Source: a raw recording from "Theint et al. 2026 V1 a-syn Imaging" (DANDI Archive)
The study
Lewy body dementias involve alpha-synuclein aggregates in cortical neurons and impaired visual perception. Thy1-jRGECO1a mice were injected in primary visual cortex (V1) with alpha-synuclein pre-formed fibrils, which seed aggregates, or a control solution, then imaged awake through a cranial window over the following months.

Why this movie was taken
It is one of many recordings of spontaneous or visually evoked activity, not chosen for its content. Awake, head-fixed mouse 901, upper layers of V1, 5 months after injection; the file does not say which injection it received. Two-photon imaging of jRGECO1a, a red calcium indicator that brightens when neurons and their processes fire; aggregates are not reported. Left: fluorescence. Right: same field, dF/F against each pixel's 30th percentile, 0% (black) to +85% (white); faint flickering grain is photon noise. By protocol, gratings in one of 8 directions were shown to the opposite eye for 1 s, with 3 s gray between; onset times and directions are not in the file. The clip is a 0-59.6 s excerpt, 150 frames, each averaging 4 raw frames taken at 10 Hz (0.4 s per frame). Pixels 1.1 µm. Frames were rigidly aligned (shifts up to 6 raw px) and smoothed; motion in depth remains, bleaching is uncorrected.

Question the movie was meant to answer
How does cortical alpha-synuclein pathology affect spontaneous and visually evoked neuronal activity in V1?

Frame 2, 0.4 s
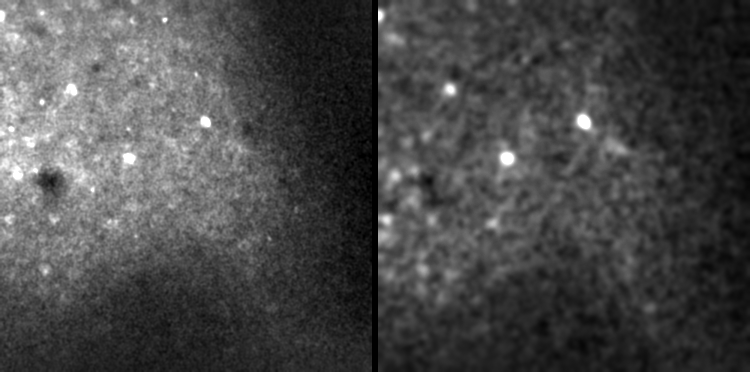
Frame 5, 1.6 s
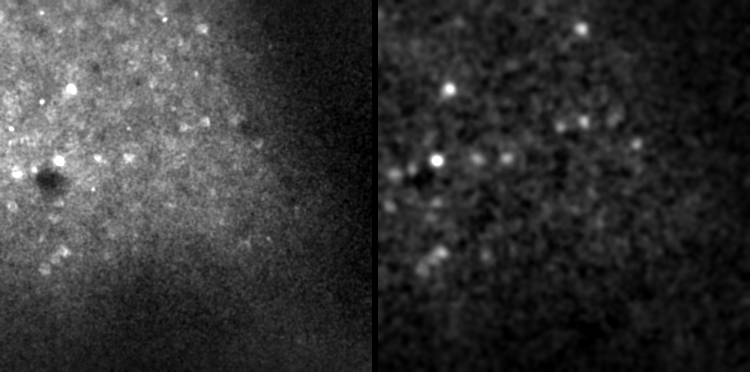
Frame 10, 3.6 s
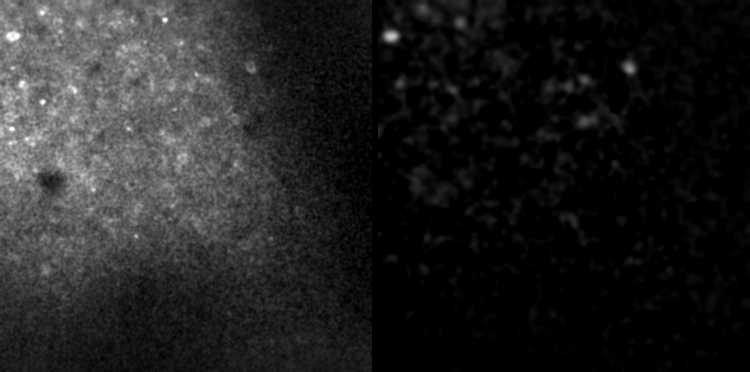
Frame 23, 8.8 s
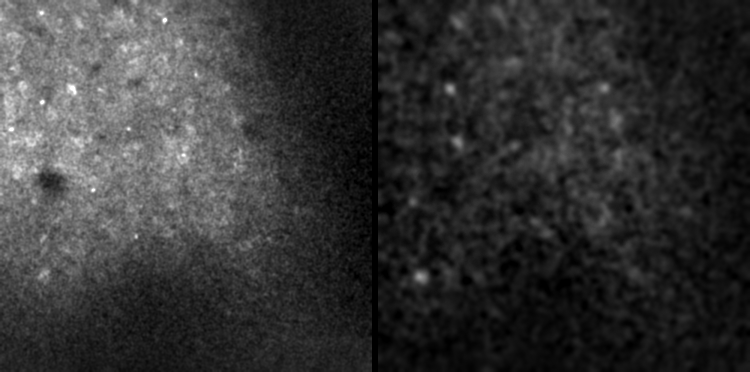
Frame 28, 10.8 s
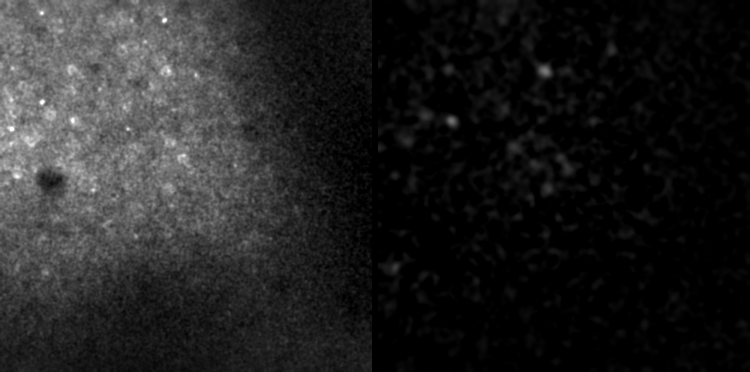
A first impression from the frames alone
A distant pair of neurons repeatedly fires together, yet each can also fire alone. Seen: both cells reach high dF/F at 0.4 s, are bright together at 47.6 and 49.2 s, and again at 54.0 s, at the same positions across nearly a minute. The partnership is not obligatory. The margin cell is raised without its partner at 16.4, 48.4 and 50.8 s, and the mid-field cell is far stronger than the margin cell at 24.0 s. Inference: because they dissociate, they are unlikely to be one structure sampled twice or a shared optical artefact. Some joint events fall between the 4 s beats, so a common spontaneous input or membership of one ensemble is likelier than common grating tuning alone. Clustered, like-to-like connectivity is known in V1, but a stable pair this selective among many active cells deserves a test.

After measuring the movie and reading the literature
Two visual cortex neurons repeatedly fire together
In one minute of recording, two mouse visual-cortex cells about 93 µm apart clearly lit up together five times, and faintly a sixth, which probably reflects ordinary membership in a larger co-firing group; why they did so was not tested.

Two compact, soma-sized bodies, M in mid-field and R near the dim right margin, brighten together in this minute of awake V1 imaging. They lie about 93 µm apart and stay put between events. M has six onsets; R is clearly raised at five and only marginally, three noise units, at the sixth. Their neuropil-subtracted traces correlate at 0.83, the highest of 13,695 pairs. A pair this strong is unlikely by chance in this field: p=0.006 when every cell is shifted in time, 0.002 when the shifts keep the two focus states apart. No single event carries the result.

Several measurements weaken it. Without the two busiest bouts the correlation is 0.53, rank 70. With focus state and whole-field signal regressed out it is 0.59, rank six, p=0.09. On event matching, another pair scores higher.

The headline needs correcting. R fires without M, at 2.8 and 16.4 s and nearly so at 51-52 s, but no M onset is clearly without R. The relation looks nested, not symmetric. Nor is it exclusive: four other cells join some events, though three of them are flat at 24.0 and 39.2 s.

Focus or movement is the main rival. Structure outside active cells flips between two states, three onsets lie at entries into one of them, and template match is poor at 46.8 s. Yet dropping poor-match and switch frames leaves 0.80, rank one, and both cells are silent through most of 5-20 s in the same state. Movement could cause both tissue shift and firing; no behaviour trace exists. Averaging to 0.4 s hides firing order, and a one-minute excerpt may favour a chance run.

Gratings alone do not fit: three of six onsets precede the 4 s neuropil beat. Directions are unknown, so shared tuning may contribute.

What is seen is repeated co-firing of one pair in one clip. The cause is untested; shared membership in a co-active group is my inference, about 55%. One of five other movies holds a similar pair, 51 µm apart, sharing three of three events. The 3-month movies of this mouse gave no matching field, so persistence is untested. Co-active V1 ensembles on and off stimulus are already published; only the nested order of this pair is left, on too few events. The injection is unknown, so nothing here bears on alpha-synuclein. The source paper could not be opened.

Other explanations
1. Focus gating, or movement causing both the shift and the firing (about 30% as main contributor). For: structure outside active cells flips between two states (split-half r 0.84); onsets at 24.0, 39.2 and 46.8 s lie at entries into one state and both cells stop near its exit; template match is poor at 46.8 s (5th percentile) and lowish at 24.0 s (15th). Against: within that state r=0.83, rank 1, and 0.81, rank 2, away from switches; both cells are silent for most of 5-20 s in that same state. Dropping poor-match frames gives r=0.82, rank 1; dropping switch frames 0.84, rank 2; both 0.80, rank 1; most of the worst-match frames show neither cell. The template measure detects an injected 1 px lateral shift (0.69 to 0.65) and 3 px (to 0.35), but was not validated for depth.

2. Shared grating tuning (about 10%). For: 0.4, 48.8 and perhaps 53.6 s fit the beat. Against: the other three precede it. Directions unknown.

3. Chance best pair among thousands (under 5% on raw traces; not excluded after regression, p=0.09).

4. One structure sampled twice or bleed-through (under 2%): R fires without M, amplitude ratios vary, separate bodies.

5. Processing. Averaging 4 raw frames (0.4 s) hides firing order and makes near-simultaneous events look synchronous. Rigid alignment and smoothing cannot link bodies 93 µm apart, and depth motion remains. The 600-of-1500-frame excerpt could over-represent a chance run of joint events; this is untested.

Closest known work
Nearest: PMC8376248 (passages opened), Perez-Ortega 2021, awake mouse V1 L2/3: pairwise coactivity tested by circular shift defines ensembles in spontaneous and evoked activity, some lasting weeks. Same: repeated co-activity on and off stimulus. Differs: cells tracked over days, no single-pair claim. Left as new: only the nested order of this one pair (R without M, no clear M without R), on six events.

PMC8643497 (passages opened): striatal PFF seeding, S1; pairwise correlation raised during whisking, not at rest. Differs: area, group averages, behaviour tracked.

PMC4040453 (passages opened): mouse V1 noise correlations fall with distance. Differs: regression over many pairs.

PMC10054929 (passages opened): like-to-like wiring in mouse visual cortex; a possible mechanism, not measured here.

PMC7318612 (abstract only): z-motion artefacts in behaving mice, relevant to rival 1.

PMC4183303 and PMC4843963 could not be opened.

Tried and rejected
One structure or bleed-through: rejected. Whole-field flash: mostly rejected, though 13 cells jump at 0.4 s. Focus switching as sole cause: not supported, but it inflates or contributes. Pure beat locking: not supported. Field match to the 3-month movies: failed. Image-change proxy: no consistent excess at joint onsets (percentiles 0.73, 0.88, 0.51, 0.01, 0.68), but not validated. Not possible: raw 10 Hz deconvolution, full recording, running or pupil, stimulus alignment.

